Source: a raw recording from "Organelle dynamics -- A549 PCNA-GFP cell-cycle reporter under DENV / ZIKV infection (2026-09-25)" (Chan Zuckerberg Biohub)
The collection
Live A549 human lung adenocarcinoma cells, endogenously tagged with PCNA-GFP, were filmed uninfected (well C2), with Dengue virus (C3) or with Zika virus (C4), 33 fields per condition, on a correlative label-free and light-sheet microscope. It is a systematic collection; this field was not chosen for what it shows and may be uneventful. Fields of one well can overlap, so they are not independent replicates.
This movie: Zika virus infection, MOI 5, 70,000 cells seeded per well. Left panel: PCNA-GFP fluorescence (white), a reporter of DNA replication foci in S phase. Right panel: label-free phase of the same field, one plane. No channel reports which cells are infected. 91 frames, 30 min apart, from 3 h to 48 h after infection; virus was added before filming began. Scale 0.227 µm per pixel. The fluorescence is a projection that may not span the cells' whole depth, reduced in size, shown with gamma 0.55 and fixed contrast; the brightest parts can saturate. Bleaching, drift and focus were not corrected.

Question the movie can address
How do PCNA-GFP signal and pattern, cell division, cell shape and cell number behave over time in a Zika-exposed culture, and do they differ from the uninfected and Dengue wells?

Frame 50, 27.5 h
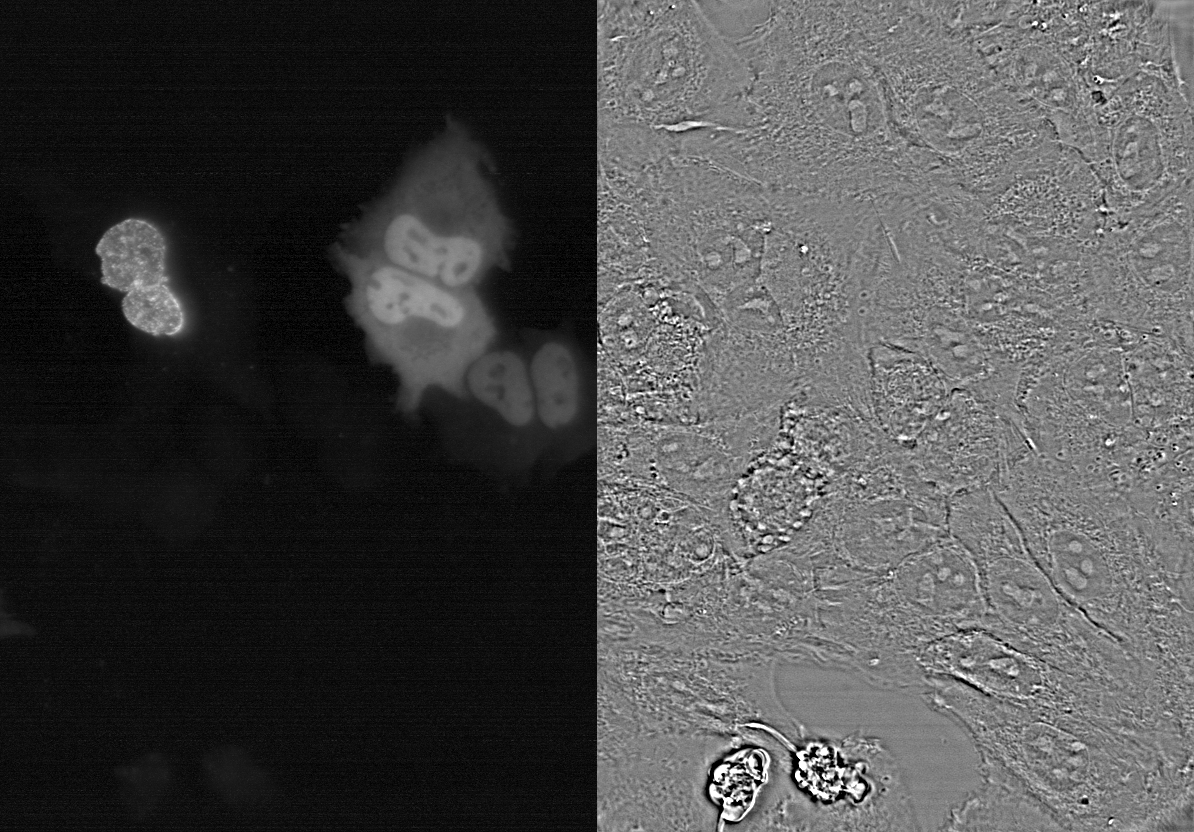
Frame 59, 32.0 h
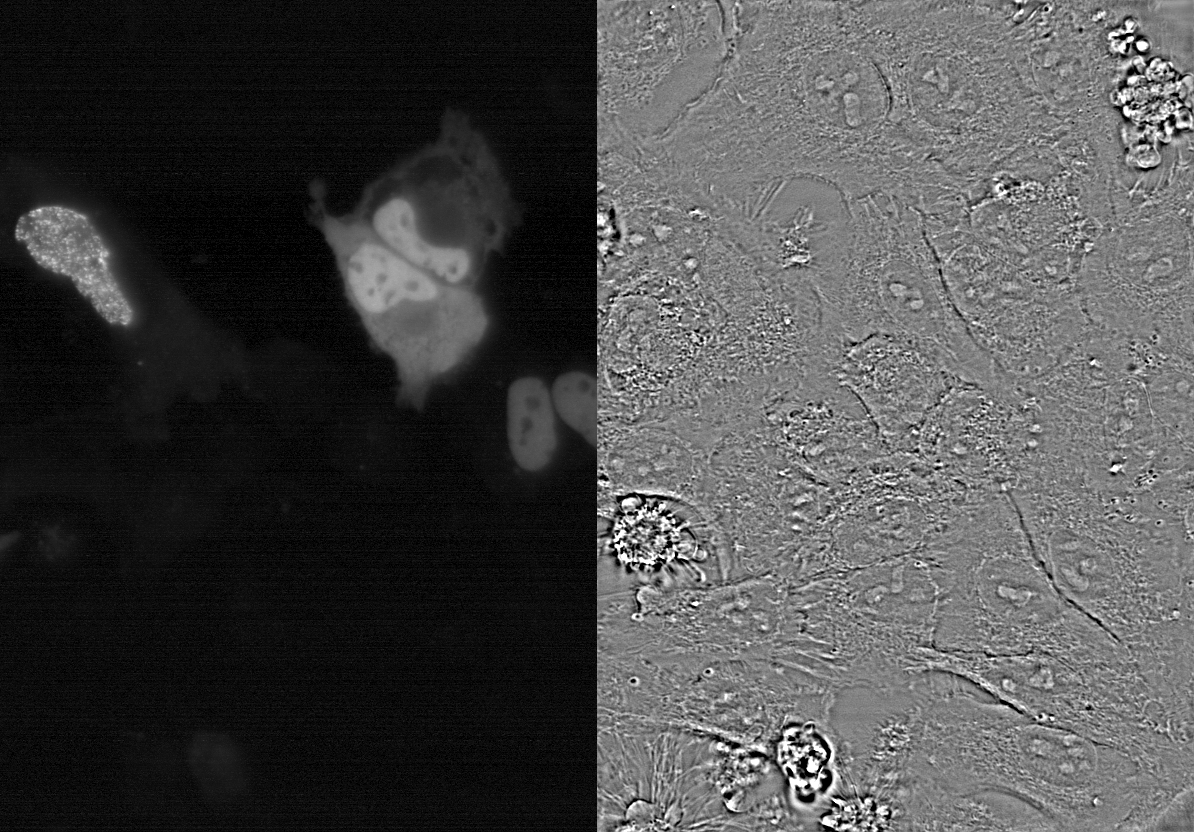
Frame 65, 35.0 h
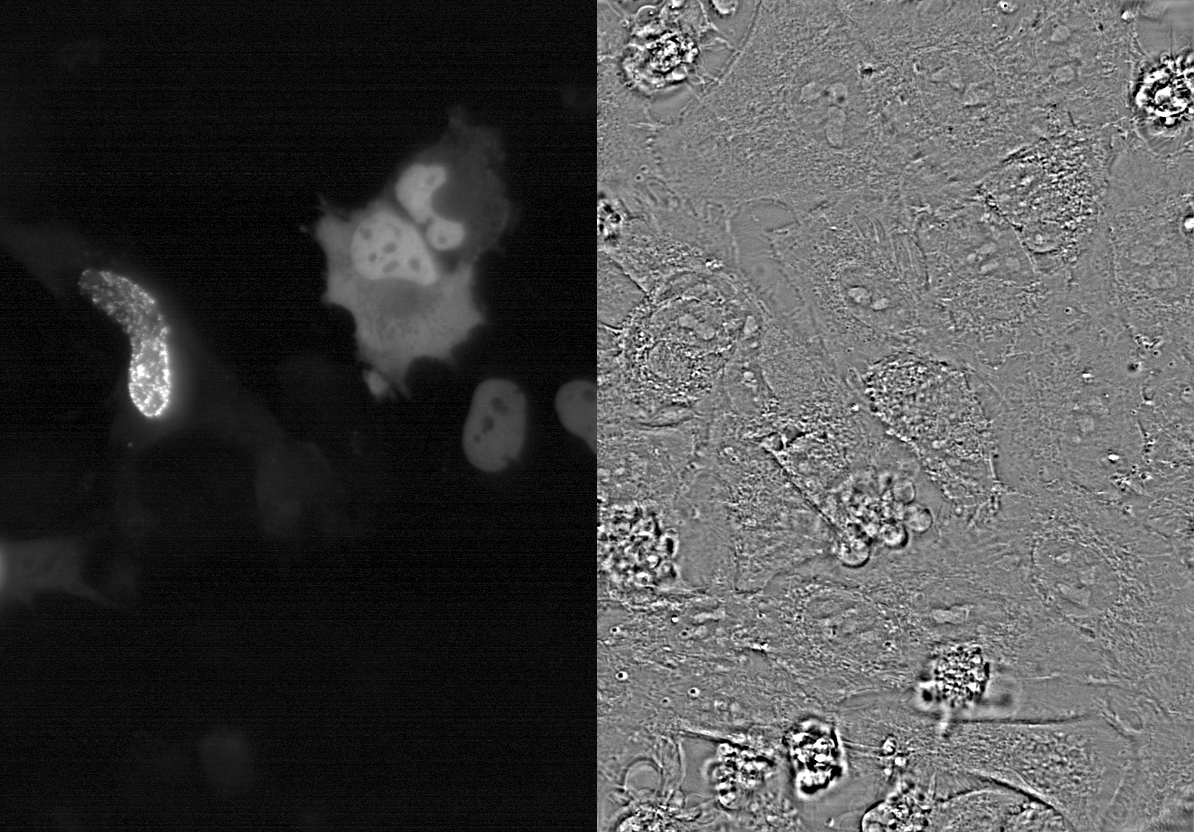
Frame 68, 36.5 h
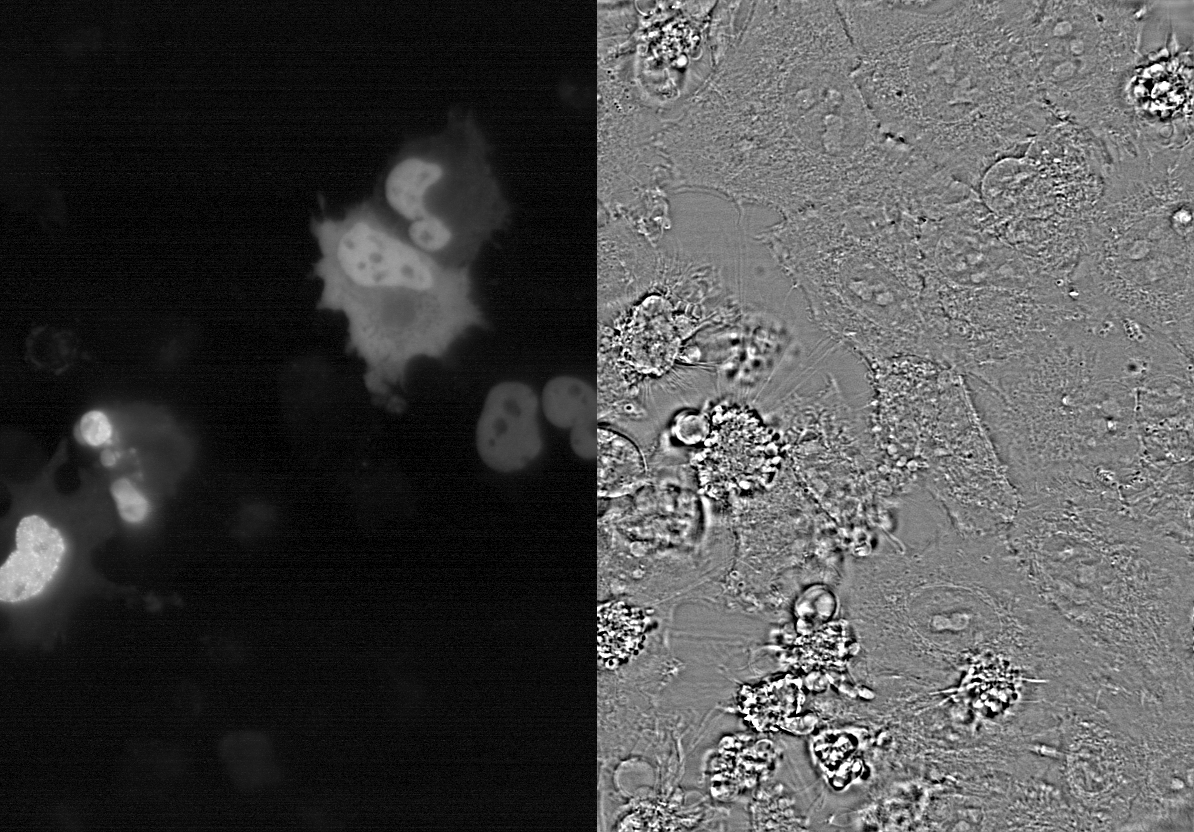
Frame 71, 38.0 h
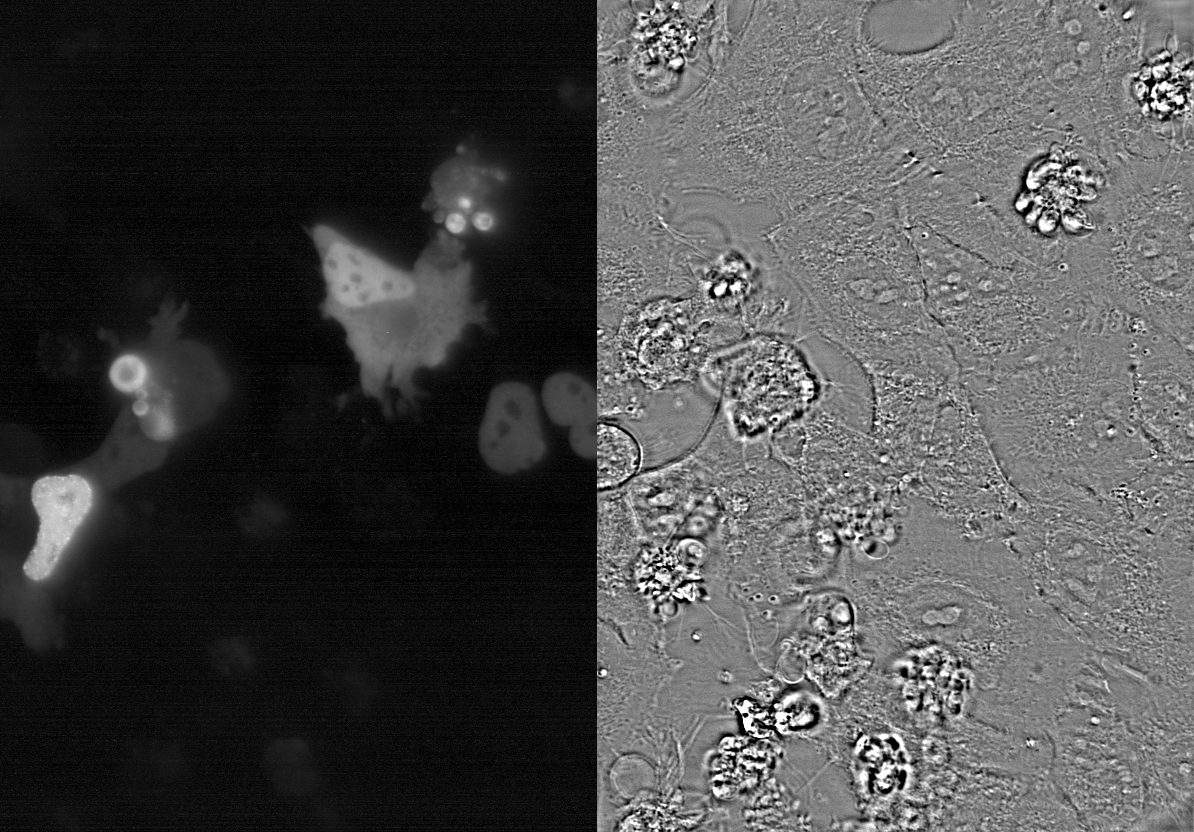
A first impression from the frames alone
Paired PCNA-poor perinuclear zones in two sisters, with opposite fates. Seen: both sisters develop a smooth-edged cytoplasmic zone that excludes PCNA within about 2–3 h of birth. The zones are roughly mirror images, and each nucleus is flattened or indented beside its zone. In one sister the zone darkens, turns granular in phase and precedes break-up at 37.5–38 h. In the other it is still visible beside the nucleus at 48 h. Known: flavivirus replication compartments, vesicle masses and the Golgi–centrosome region can all displace cytosol and indent nuclei. Inference: the shared timing suggests something set by inheritance or by division, and its growth, rather than its presence, may go with death. High cytosolic PCNA acts as a negative stain here, so the dimmer cousins could carry the same zone unseen.

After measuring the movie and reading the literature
Dark zones beside nuclei in Zika-exposed cells
After one cell in a Zika-exposed culture divided, each daughter showed a patch beside its nucleus that held less of the glowing protein; it looks like the virus's known membrane factory, but no stain tests that, and in this one pair the patch did not tell the daughter that died from the one that lived.

What could not be tested comes first. No channel marks virus, ER, Golgi or centrosome, so the identity of the zones is inferred. My two unbiased searches failed at cell edges and did not separate infected from uninfected wells. The evidence below comes from hand-chosen cells and directions.

Soluble PCNA-GFP enters the cytosol after mitosis, so membrane-packed regions can appear as shadows. A bright cell divides at 24-24.5 h, and by 25.5-27.5 h each daughter shows a darker patch on the outer side of its nucleus. In the lower sister the dip deepens from 0.14 to about 0.26 and lasts to at least 39 h; it is visible again at 48 h. In the upper sister the patch is seen by eye, but my profile did not confirm it (-0.12 to 0.16). What was measured there is a nucleus turning crescent-shaped, a threefold fall in nearby cytosolic signal, and coarsening across the cytoplasm rather than in the zone alone, before break-up at 36.5-37.5 h. The mother had no visible zone.

Dips above 0.25 occurred in 3 of 4 selected Zika cells, 0 of 4 uninfected and 0 of 1 Dengue. One uninfected daughter reached 0.22, so the first hours of the target zone are not distinctive. Paired zones appeared in 1 of 4 Zika pairs inspected. A C4_0264 cell that did not divide during filming went from 0.003 at 11 h to 0.37 at 27 h, so division is not required. Nuclear denting is not a reliable companion: that cell's nucleus stayed smooth, and kidney-shaped nuclei occur in uninfected cells.

Growth did not predict death in the cases seen. The survivor's zone deepened too, and a Dengue cell that died at about 19 h had dips of only 0.03-0.07 beforehand.

I put the known perinuclear Zika replication compartment at about 0.55 and the ordinary Golgi-centrosome region at about 0.3. Published live imaging shows ER converging into perinuclear compartments of 50-300 um2 (PMC10754076); stained cells show perinuclear Zika factories but dispersed Dengue (PMC5915449). What is left as new is small: a negative-contrast view and one followed pair. Projection and cell thinning can alter dip depth and signal loss, and the corpse overlying the survivor at 41-46 h makes those frames unsafe. The record carries no paper. Staining tracked cells for dsRNA/NS3, ER and Golgi would decide it.

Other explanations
(a) Ordinary Golgi-centrosome region rebuilt after mitosis: about 0.3. For: uninfected C2_A daughter 0.15-0.22 (f24-28), C2_C 0.14 in one frame, C2_B up to 0.13; timing and outer-side site. Against: none of the 4 uninfected cells exceeds 0.25 by axis profile; does not predict a dip growing over 16 h in a non-dividing cell. 
(b) Stress, vacuolation or early death change: about 0.1. For: the upper sister and the C4_0170 cell die; coarsening is cell-wide. Against: lower sister intact at 48 h. 
(c) Projection or thickness: about 0.05 as the whole explanation. The raw volume is shown as a projection that may not span the cell, so flattening or overlap can change dip depth, and thinning could contribute to the upper sister's signal loss; bleaching is uncorrected. Corpse overlap at f77-87 is such a case. Against for the lower zone: it persists across frames while flanking cytosol stays bright. Frame excerpting is unlikely to matter, since all frames are kept at 30 min; gamma was inverted before measuring. 
(d) Division or inheritance as a timing contribution (can coexist with a or main): about 0.1. For: mother without visible zone, both daughters with one. Against: 1 of 4 Zika pairs; C4_0264 non-dividing cell.

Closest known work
Nearest: PMC10754076 (opened at passages): live superresolution of Zika-infected cells; ER clusters grow, merge and converge in perinuclear main replication compartments of 50-300 um2. Same: site, size range, growth. Differs: positive ER label; passages read contain nothing on PCNA exclusion, host-cell division or sister fates. It notes that uninfected cells have a comparable perinuclear ER-rich region (about 22% of cell area), which supports rival (a). Left as new: only the incidental negative-contrast view with PCNA-GFP and one sister pair followed through division. 
PMC5915449 (opened at passages): stained Vero cells; perinuclear Zika factories from 12 h, Dengue evenly spread. Fixed cells. 
PMC8435300 (opened at passages): EM, very large Zika factories of deranged ER; Golgi next to the nucleus in controls. Fixed cells. 
PMC13517270 (opened at passages): Zika compartment is a toroidal ER structure adjacent to the nucleus. 
PMC9640912 (opened at passages): live Dengue-infected cells, perinuclear ER signal rises over 20 h, not in uninfected. 
PMC7708840 (abstract only): dense tubular ER matrix in Zika. 
PMC5180086 (abstract only): Zika mitotic abnormalities and apoptosis in neural progenitors.

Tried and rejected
Results against the reading are included. Automatic dip search: contaminated by neighbours and merged nuclei. Enclosed-basin detector: main 4 basins >300 px, C4_0170 3, C2_0271 0 (64 bright-nucleus observations), C2_0355 3 (71), Dengue 0 (31); not individually reviewed, misses visible zones. Dark-disc search: above 0.12 in 88-100% of observations in every movie, with no separation of wells (medians 0.37 main, 0.43 C4_0170, 0.24 and 0.29 uninfected, 0.33 Dengue); rejected for cell-edge effects, not as support. Pair-tracked maximum ray: lower sister 0.06-0.35, upper 0-0.24, uninfected C2_C right 0.10-0.33, C2_A lower 0.07-0.25, C2_0355 up to 0.59, others to 0.95 at cell borders, early Zika pair mostly <0.19 (one value 0.36), Dengue 0.02-0.20; it does not separate wells. Hand discs: lower sister 0.10-0.57, upper invalid (-3.6 to 0.31, discs off the cell). Axis profiles kept but directions chosen by eye. A check crashed; a check returned nothing. Correction to my first version: the Dengue cell profiled in a check is the sister that died, not the survivor.

